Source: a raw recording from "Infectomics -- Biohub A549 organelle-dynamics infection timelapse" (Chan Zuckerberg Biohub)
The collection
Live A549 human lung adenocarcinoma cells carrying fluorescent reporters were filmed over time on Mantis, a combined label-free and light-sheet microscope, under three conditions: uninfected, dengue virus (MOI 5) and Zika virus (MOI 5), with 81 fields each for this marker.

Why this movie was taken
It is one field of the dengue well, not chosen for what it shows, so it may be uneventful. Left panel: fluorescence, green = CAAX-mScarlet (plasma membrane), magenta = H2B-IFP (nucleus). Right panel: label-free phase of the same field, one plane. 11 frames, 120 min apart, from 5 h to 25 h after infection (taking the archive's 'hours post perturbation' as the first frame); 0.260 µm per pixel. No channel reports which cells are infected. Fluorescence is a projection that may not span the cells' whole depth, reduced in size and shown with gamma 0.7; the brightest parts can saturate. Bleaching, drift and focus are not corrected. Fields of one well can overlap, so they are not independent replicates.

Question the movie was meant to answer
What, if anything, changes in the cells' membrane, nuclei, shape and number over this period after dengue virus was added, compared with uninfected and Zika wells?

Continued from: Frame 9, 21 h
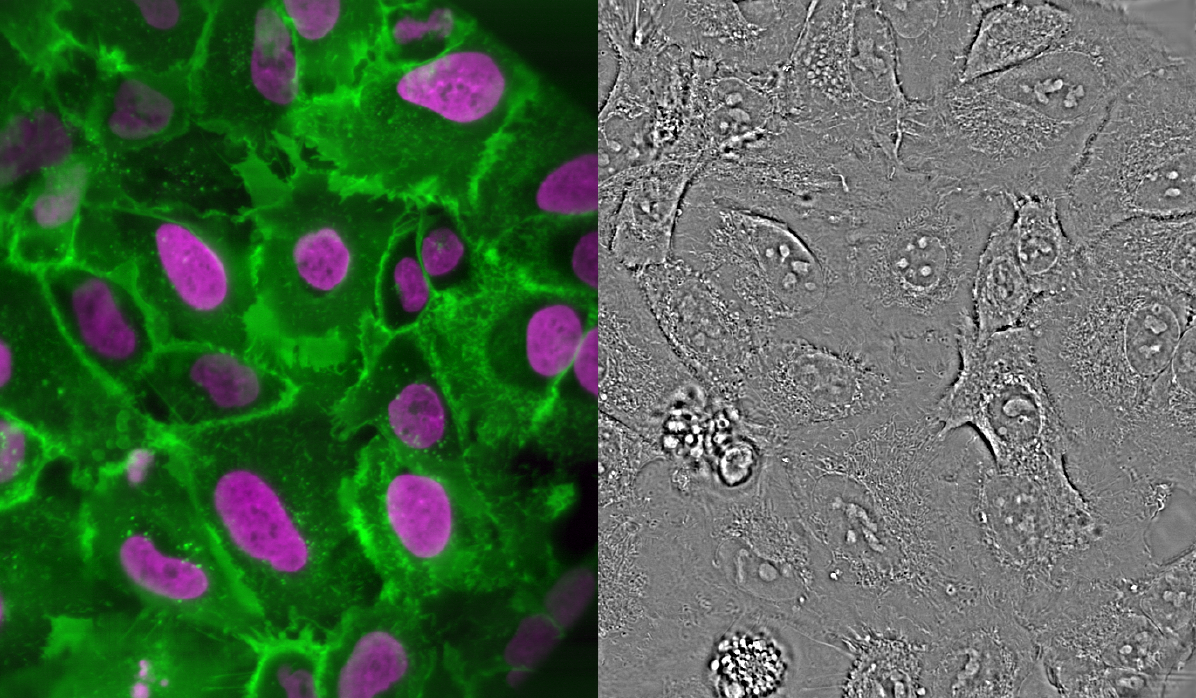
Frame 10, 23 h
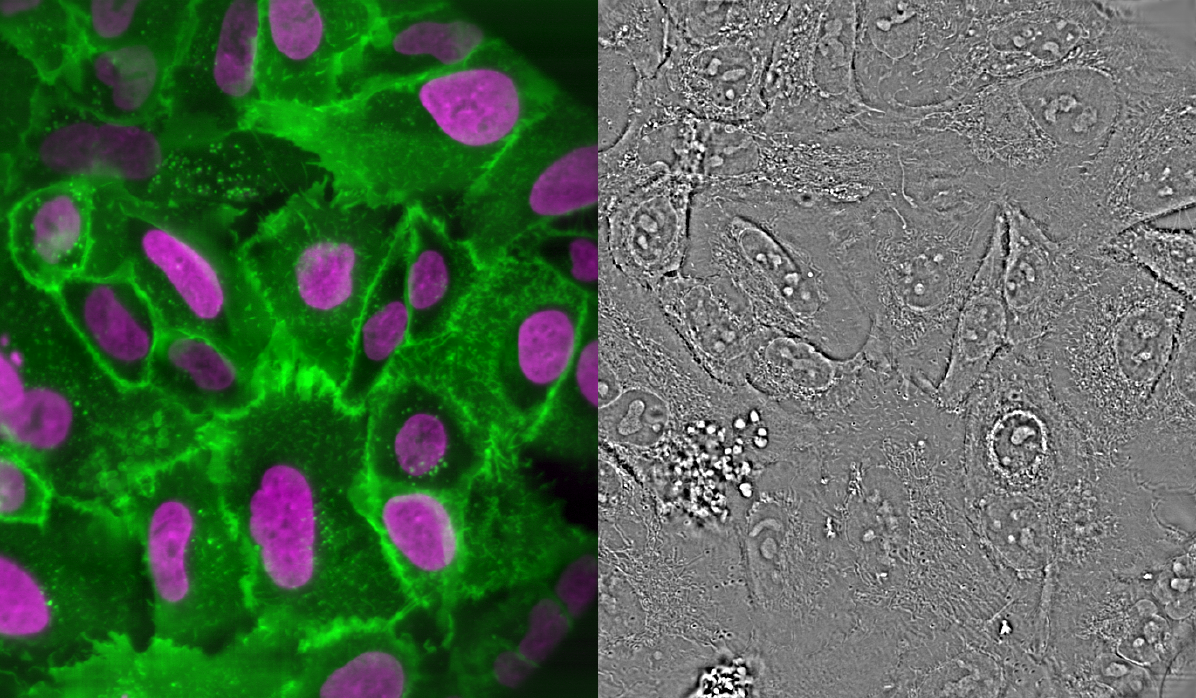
The surviving cells are respreading while the apoptotic remains break up. The two daughters have lengthened into spindles along their shared boundary, and their nuclei have enlarged from about 95 to 125 µm², consistent with continued recovery from mitosis.

The vesicle-rich cell has relaxed its concave edges and fills a broader outline, so its contraction was reversible. The granules ringing its nucleus in phase have been there since it spread at 7 h, while CAAX puncta have favoured one side, suggesting a mixture of organelles, perhaps lipid droplets or lysosomes besides endosomes. Dengue can reorganise perinuclear ER, but a ring already present at 7 h is not evidence of late viral remodelling. Toward the upper left, the cell with the dim, lobed nucleus has apparently crawled inward and stretched; its nucleus is now about 30 µm long with a small H2B bump, so the abnormality has not killed it.

The blebbed cluster on the left has loosened into scattered CAAX-lined vesicles and lost its H2B body, probably through disintegration after apoptosis. Small H2B bodies near the left-edge nuclei may be its displaced or engulfed fragments, or micronuclei. Below it, the kidney-shaped nucleus has straightened and turned. The neighbouring large-nucleus cell now meets the cell above at a folded, CAAX-rich border, closing space between them.

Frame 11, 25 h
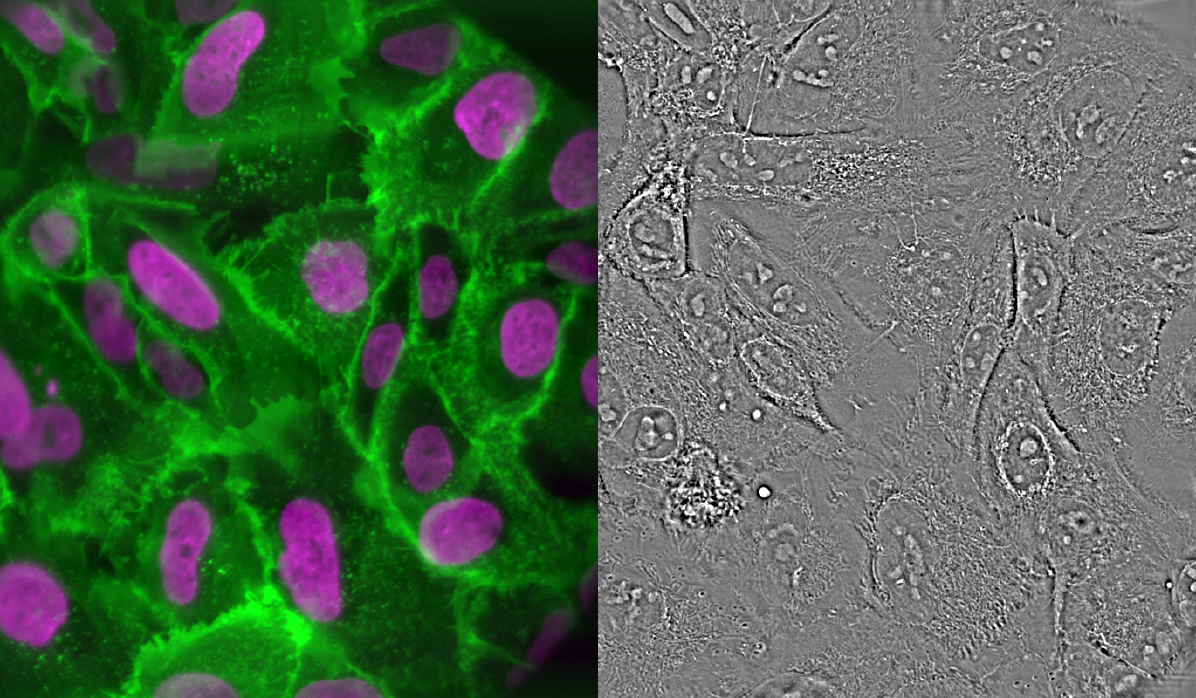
The layer ends the movie still crawling, with most cells spread and their nuclei intact. The large-nucleus cell's folded border with the cell above has gone. Its nucleus has moved down, leaving a thin CAAX sheet, probably overlapping lamellae, so that contact was transient. From the lower edge, another cell has pushed up a broad, CAAX-rich serrated front, probably driven by actin assembly.

The daughters' nuclei have moved apart, from about 17 to 22 µm between centres, and have lengthened without narrowing as the cells elongate. The vesicle-rich cell now tapers up between them with concave sides, again alternating between spreading and contraction; its perinuclear granules persist. The cell with the long, dim, lobed nucleus also persists, spread and with CAAX puncta.

The left apoptotic cluster has collapsed into a compact granular mass with a diffuse CAAX patch, perhaps through degradation or uptake by a neighbour. The small H2B body nearby remains. The lower remains are no longer visible and may have drifted away.

By 25 h this field shows two mitoses, scattered deaths and no widespread cytopathic change. Low infection, slow damage or tolerated replication could all explain that: in other work, A549 cells that were all dengue-infected looked no different from mock cells at 28 h (PMC3966871). Only the control wells can test for an excess of death.

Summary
A549 cells crawl by coupling actin-driven protrusion to adhesion turnover and rear contraction, and they remodel the whole cell to divide. Here they did both while dengue, if present, stayed unlabelled. At 5 h the layer was open and its nuclei were in interphase. One cell rounded up with condensed H2B by 7 h and had probably divided by 9 h, though its daughters were not securely traced. From 9 to 17 h cells filled most open substrate, with local reopening, formed CAAX-rich ruffles and switched between spreading and contraction, with some nuclei deforming and recovering. A granular cell with dim, separate H2B bodies appeared at 17 h; it most likely survived to 25 h as a spread cell with a large, lobed, probably micronucleated nucleus. A second mitosis at 19 h produced two identifiable daughters by 21 h, which had lengthened by 25 h. Blebbed remains with weak H2B, probably apoptotic, appeared from 19 h near the lower edge and at 21 h on the left, then dispersed or collapsed. Most cells ended spread, with intact nuclei.

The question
This movie answers it partly. It shows what changed, but not whether dengue caused it. Visible nuclei rose from roughly 18 at 5 h to about 30 at 25 h. Two observed mitoses (7, 19–21 h) cannot account for that, so immigration, and perhaps divisions missed between frames, probably contributed. The layer became nearly continuous, mostly by 19 h. Membrane and shape changes were mostly local and reversible (11, 15, 17–19, 23–25 h), and median nuclear area stayed near 200 µm², with no sustained field-wide rounding or shrinkage. Nuclear H2B signal fell by about half from 7 to 25 h, but it also fell by about a third in two uninfected fields and one Zika field, so bleaching or dimmer newcomers may explain it. Those uninfected fields also gained nuclei, filled in and contained mitoses, and one formed a multilobed nucleus after mitosis, so none of these needs infection. Probable deaths here were few and late (19–25 h). With no infection marker and so few fields compared, neither a dengue effect nor its absence can be concluded. In other work, fully infected A549 cells still looked like mock cells at 28 h (PMC3966871), and infectious virus left A549 cells from only about 16 h (PMC4697809), so a quiet field does not exclude replication.

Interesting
1. Two closely apposed nuclei at the right edge stayed together with a CAAX line between them from 5 h to 21 h, while neighbours rearranged; by 23–25 h they had drawn apart on either side of a cell border visible in phase and CAAX. Two adherent cells, perhaps sisters, now fit better than one binucleate cell. Full-depth imaging with a junction and midbody stain would decide.

2. The vesicle-rich cell kept its CAAX puncta largely on one side of the nucleus for much of the movie, while phase granules ringed the nucleus from 7 h to 25 h, too early and too steady to signal late viral remodelling. Organelle identity is not clear. Endosomes, lysosomes or lipid droplets are possible. Rab5, LAMP1 and lipid-droplet stains, with dsRNA or NS3 to identify infection, would test this.

3. The left apoptotic cluster lost its recognisable blebs and H2B body within about four hours (21–25 h), while a small H2B body lay beside nearby nuclei. Neighbours may be engulfing it, but breakup or drift fits too; confidence is low. Faster three-dimensional imaging with annexin V and a pH-sensitive label would distinguish these, and would show whether viral remains enter neighbours.

